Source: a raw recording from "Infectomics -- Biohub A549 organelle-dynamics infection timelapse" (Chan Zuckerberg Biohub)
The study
Live A549 human lung adenocarcinoma cells carrying fluorescent organelle reporters are imaged over time on a combined label-free and light-sheet microscope, uninfected or infected with a flavivirus. With this marker, 8 uninfected and 8 Zika virus (MOI 5) fields were filmed.

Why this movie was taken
It is one infected field of that collection, made to follow organelles during infection; it was not chosen for any event. Top panel: fluorescence, green = G3BP1 (cytosolic; gathers in stress granules), magenta = mCherry viral infection sensor. From general knowledge, not the record, such sensors are anchored in the endoplasmic reticulum and move into the nucleus once cut by the viral protease. Bottom panel: label-free phase of the same field, one plane. 100 frames, 10 min apart, from 15 h to 31.5 h after infection (taking the archive's time as the first frame); virus addition is not filmed. 0.189 µm per pixel. Fluorescence is a projection that may not span the whole cell depth, shown with gamma 0.7 and fixed contrast; the brightest parts can saturate. Bleaching, drift and focus are uncorrected.

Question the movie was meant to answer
Do the distribution of G3BP1, the sensor signal and the shape of the cells change over this period of infection, and if so when and in which cells?

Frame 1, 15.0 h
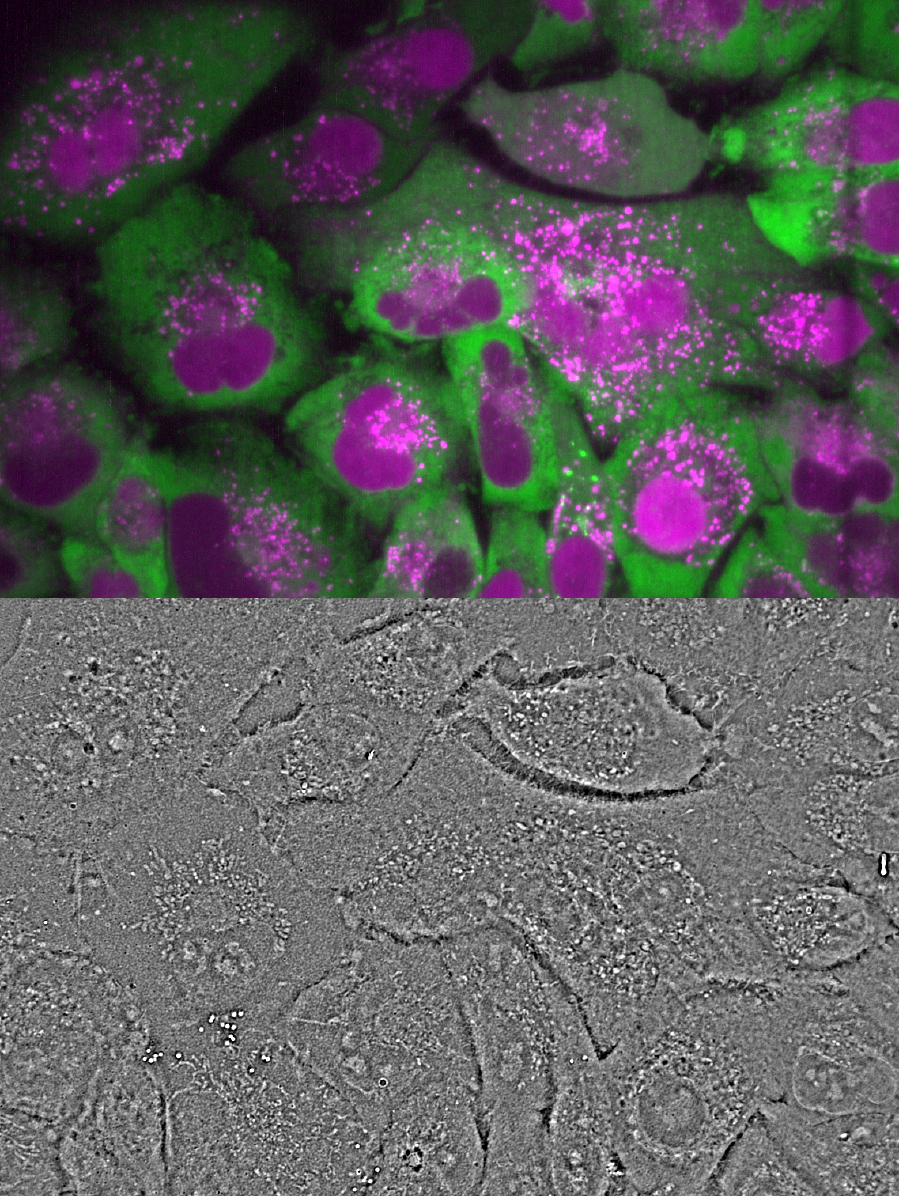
These A549 lung epithelial cells report on two sides of an infection. G3BP1 is an RNA-binding protein that normally stays dispersed in the cytosol. When translation initiation stalls, it condenses with untranslated mRNA into stress granules. Zika virus translates and copies its RNA on remodelled ER membranes, where its NS2B-NS3 protease should cut the sensor and free mCherry to enter the nucleus; a similar ER-anchored reporter moves to nuclei only once the protease is active [PMC9640912]. Zika often suppresses stress granules [PMC6613768], so strong infection need not produce them.

At 15 h most cells are spread and attached, and their G3BP1 is diffuse and largely excluded from nuclei. One narrow cell low in the field holds a few bright G3BP1 foci, which could be stress granules or other aggregates. Sensor already fills many nuclei, most strongly in a round-nucleus cell near those foci. It is scarcely above the cytoplasm in others, such as the spread cell right of the round-nucleus cell, and the raised, pale cell near the top shows no distinct nuclear signal. In two uninfected fields of this collection nuclei stay mostly sensor-poor, so baseline leakage is unlikely to explain the strongly filled ones, and protease activity has probably risen in some cells before others. Perinuclear sensor puncta and lobed nuclei beside a sensor-rich juxtanuclear zone also occur in those uninfected fields, so neither marks infection; the puncta are probably mCherry persisting in lysosomes.

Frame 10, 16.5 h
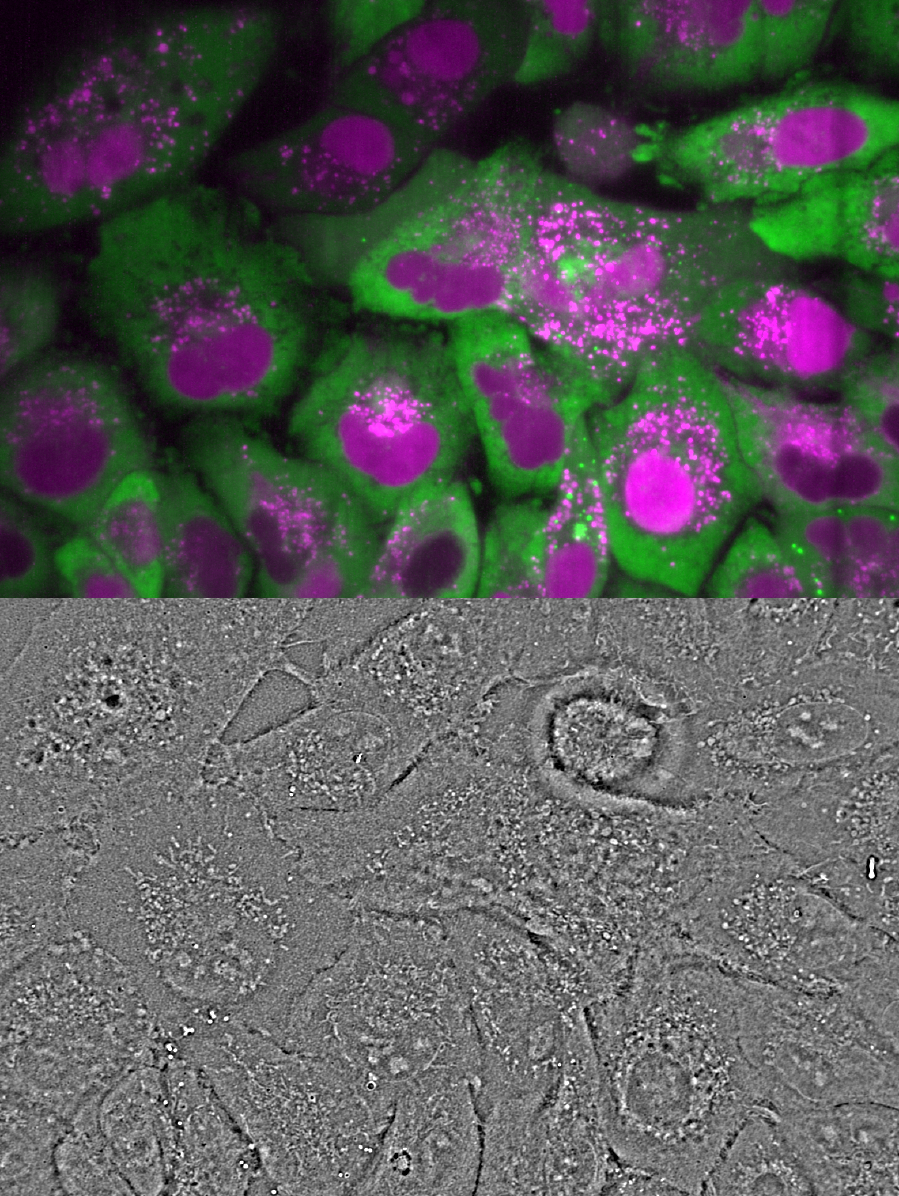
Stress-granule assembly looks brief in one cell. By 15.3 h the large central cell has scattered small G3BP1 foci through its cytoplasm, and by 16.5 h most are gone while a juxtanuclear G3BP1 clump has become clearer. The foci probably dissolved, moved inward or fused. In the narrow cell below, foci also give way to a larger clump. Most other cells keep G3BP1 diffuse despite nuclear sensor.

Infection-stage cultures still divide: a low cell rounds by 15.3 h, holding retraction fibres, blebs at 16.0 h and respreads by 16.5 h, apparently as two cells. The pale upper cell also rounds, by 15.7 h, but stays round without visible division, so delayed mitosis or death both remain possible. Its missing nuclear signal at 15 h may therefore reflect nuclear-envelope breakdown or damage, not low protease activity.

Nuclear sensor rises in the cell right of the central one, consistent with continuing cleavage there, though nuclear shape or depth may contribute.

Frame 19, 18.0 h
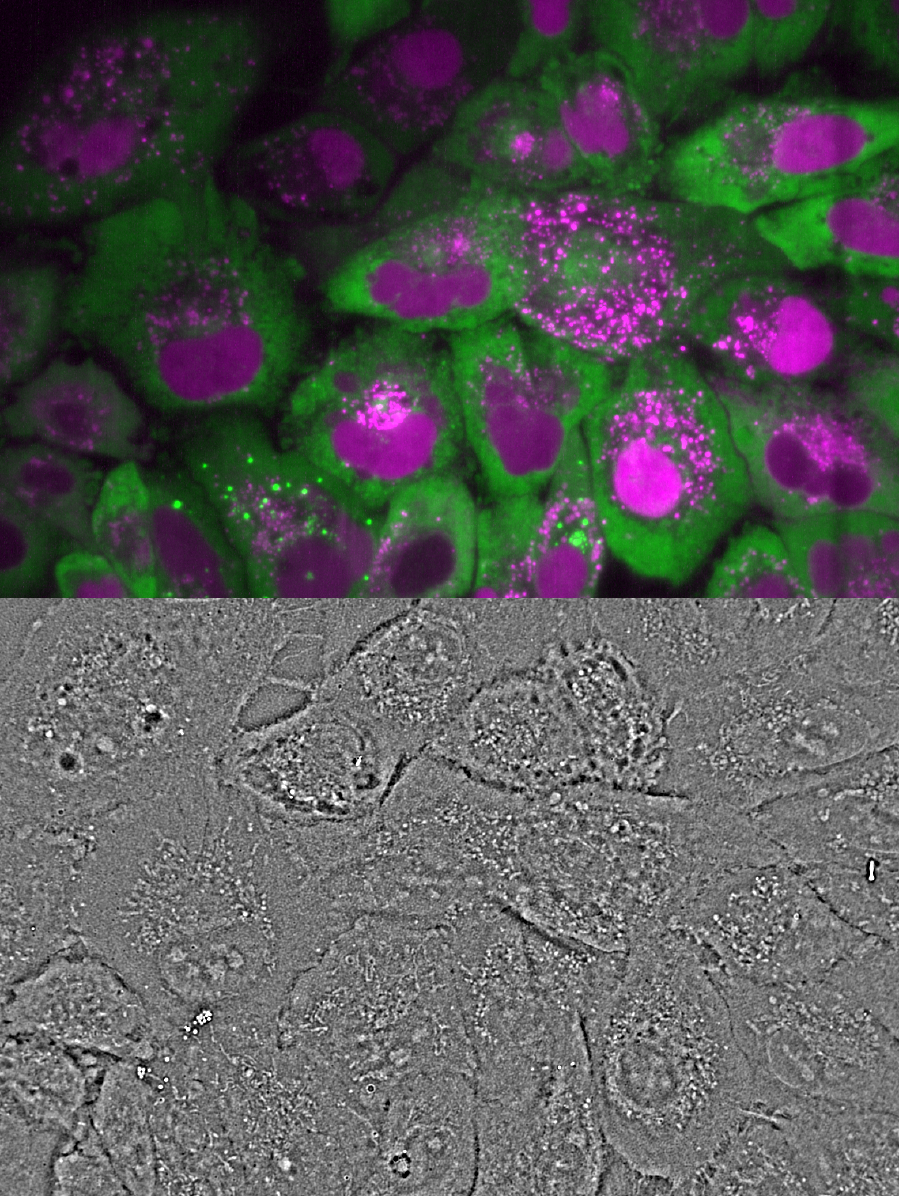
Infected-stage cells are still completing mitosis. The pale round cell near the top blebs at 16.7 h, then spreads as two cells whose nuclei regain sensor. This settles the earlier ambiguity: it was dividing, and its missing nuclear signal probably reflected nuclear-envelope breakdown. A cell at the left edge follows, rounding by 17.2-17.3 h with its nuclear sensor dispersed and flattening as two smaller cells by 18.0 h.

The two daughters of the low cell that divided at 16.0 h both assemble G3BP1 foci, from about 16.8-17.0 h. In the broader daughter they are numerous and become fewer, larger and brighter by 18.0 h, consistent with stress granules growing and fusing; the narrow sister keeps only a few. The paired timing suggests that exit from mitosis, or a state inherited from the mother, helps to trigger stalled translation, although most neighbours stay diffuse and the trigger is unseen.

In the large central cell, the G3BP1 clump disperses, nuclear sensor fades gradually and sensor puncta coarsen around a central zone. It stays flat, so early mitosis, nuclear-envelope leakage or a nucleus leaving the imaged depth all remain possible. The cell just left of the upper daughters gains a first curved clear space beside its nucleus by about 18.0 h, an early sign of vacuolation. The narrow cell keeps its clump.

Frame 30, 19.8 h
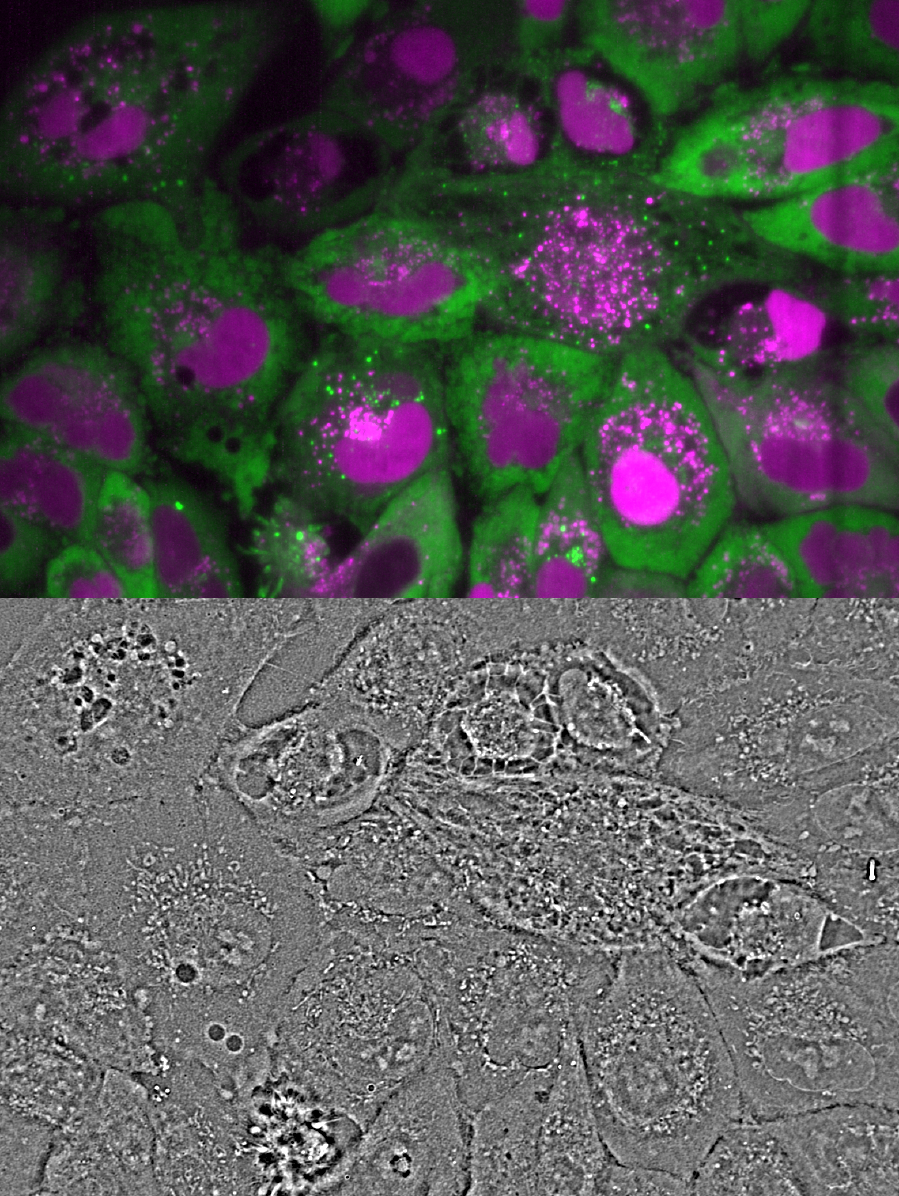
Infected-stage cells now begin to vacuolate, and one dies. In the cell left of the upper daughters, gaps open in cytosolic G3BP1 by about 18.2 h. Both daughters follow by about 18.5 h, and the cell right of the central one from about 18.8 h. The spaces enlarge gradually, are sharply bounded in phase and lie beside nuclei that keep sensor, so large vacuoles displacing cytosol fit better than sudden membrane rupture. Zika causes such vacuolation in other cells [PMC7508361]. The upper-left cell gains many smaller vacuoles of its own.

The broader low daughter that built G3BP1 foci stays spread until 18.7 h, then within 10 min collapses into a blebbing body that keeps some foci. This resembles apoptosis, but its narrow sister also holds foci and stays spread, so foci alone do not predict death.

Stress-granule-like foci are also short-lived elsewhere. The cell below left has many by 18.2 h and stays spread. The spread cell right of the round-nucleus cell gains a burst at 19.0 h and loses most by 19.7 h, while a juxtanuclear G3BP1 clump becomes clearer. The central cell narrows without rounding, its puncta crowd inward and G3BP1 foci appear by 19.5 h, making injury likelier than mitosis.

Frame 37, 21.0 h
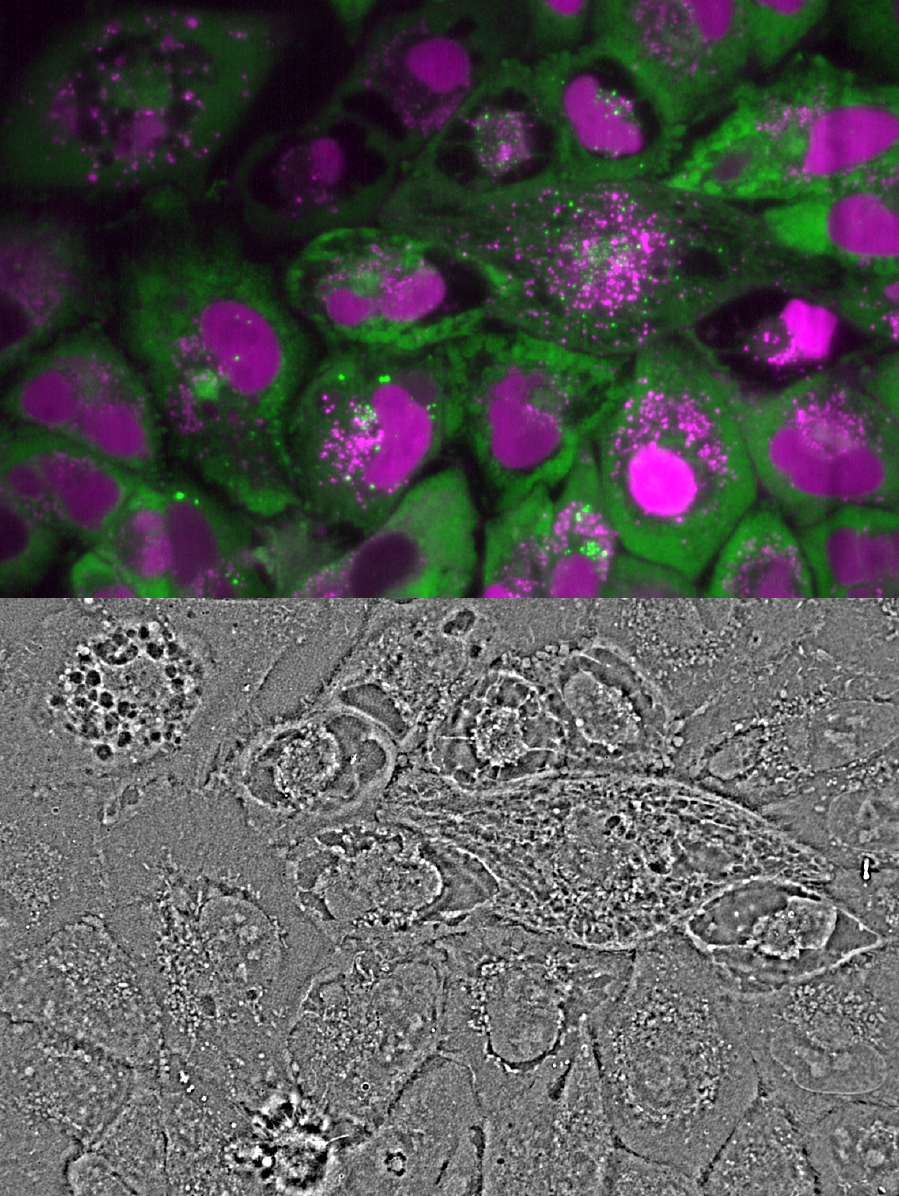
Vacuolation is spreading, and its gradual onset continues to favour vacuoles displacing cytosol over membrane rupture. In the cell left of the central one, gaps in G3BP1 appear by about 20.0-20.2 h and enlarge until a clear space borders its nucleus by 20.7 h. The cell below the central one follows from about 20.3 h, and the bright upper-right cell becomes mottled by 21.0 h. G3BP1 remains between the gaps, as expected if swollen membrane compartments, probably ER-derived, are enlarging and merging. Most affected nuclei retain sensor.

The sensor is meanwhile turning on in a late cell. The spread cell right of the round-nucleus cell, whose nucleus was sensor-poor until about 18 h, brightens there steadily between 20.0 and 21.0 h as its cytoplasmic sensor falls. That is the pattern expected when viral protease frees mCherry, and it follows this cell's burst of G3BP1 foci by an hour or so.

The collapsed low cell extrudes G3BP1-containing blebs until 20.5 h, then loses most fluorescence while its remains persist, suggesting lysis after apoptosis-like death, or movement out of the imaged depth. Foci in the spread cell below left become fewer and larger without collapse, while those in the central cell gather among its sensor puncta. The upper-left cell's vacuoles swell into a ring.

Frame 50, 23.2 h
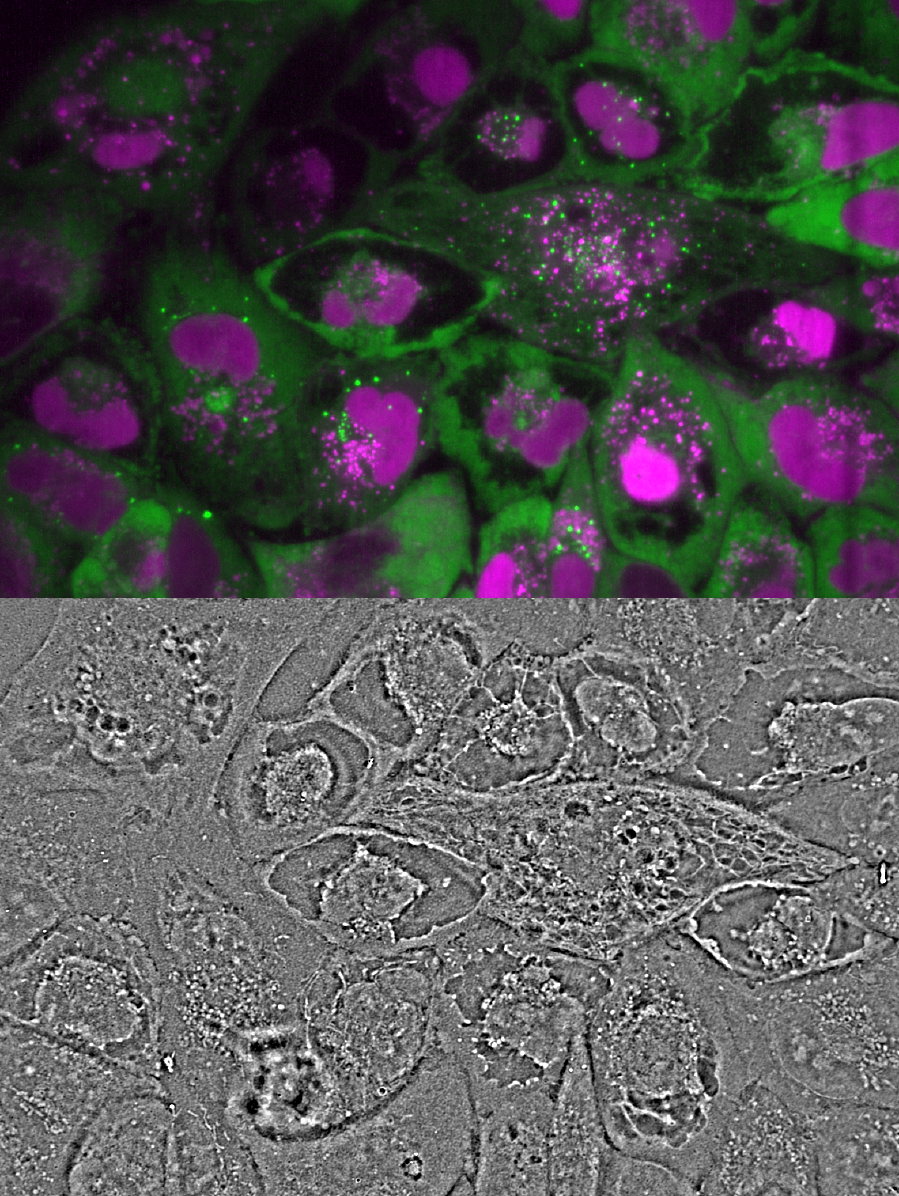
Vacuolation now runs from small gaps to near-complete takeover of the cytoplasm. In the cell left of the central one, the spaces merge until G3BP1 is squeezed into a thin rim and a core around the nucleus by about 22.5 h; the mottled upper-right cell follows almost together. The round-nucleus cell starts with a gap by 21.7 h and has more by 23.2 h, a left-edge cell clears around its nucleus by 23.0 h, and the G3BP1-poor cell near the top enlarges its own spaces. Retained rims and nuclear sensor support swelling membrane compartments, probably ER-derived, over lysis. The brightest sensor cell vacuolates late, so sensor level does not set the timing, although expression may differ.

Nuclear sensor keeps rising in the spread cell right of the round-nucleus cell until about 21.7-22.0 h, reaching roughly twice its 18 h level, then levels off; this fits a late onset of protease activity in one cell. The upper-left cell's vacuoles spread into larger gaps by 22.2 h, then begin to shrink, so its swelling can reverse. In the central cell, puncta spread out and a faint nucleus reappears among them, which fits a nucleus returning to the imaged depth better than permanent envelope failure.

G3BP1 foci scatter through the cell at left-centre from 21.3 h and also appear in vacuolated upper cells, so the two responses can coexist.

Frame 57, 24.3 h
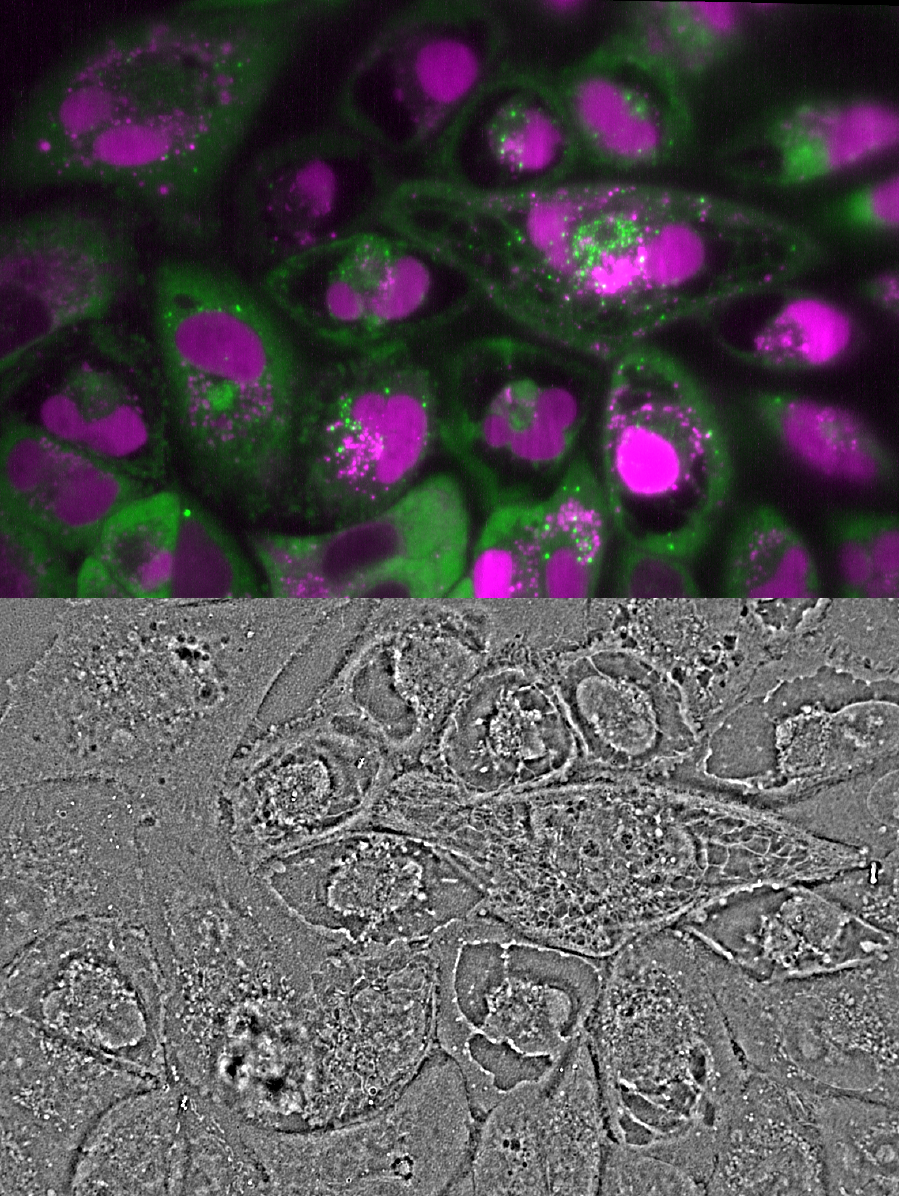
Swelling compartments continue to merge around nuclei that keep their sensor. In the cell below the central one, most G3BP1-containing bridges disappear by 23.7-24.0 h, leaving broad clear spaces above and below the nuclear core inside a thin cytosolic rim; phase shows both sharply bounded. In the round-nucleus cell the gaps enlarge but stay divided by thin partitions, so its compartments have not yet fused. This stepwise growth further supports vacuolation over lysis. The upper-left cell's large gaps have gone by 23.8 h, so cytosol can refill vacuolated regions.

The central cell's large, bright, two-part nucleus at 24.3 h is probably not a sudden protease burst: the imaged depth shifts within one frame, as flat margins dim across the field. Its nucleus, or two nuclei, therefore probably lie mostly above the depth imaged before. G3BP1 foci remain clustered between its nuclear parts. Small foci also appear in the round-nucleus cell by 24.2-24.3 h, perhaps early stress granules, although the depth shift may have exposed them.

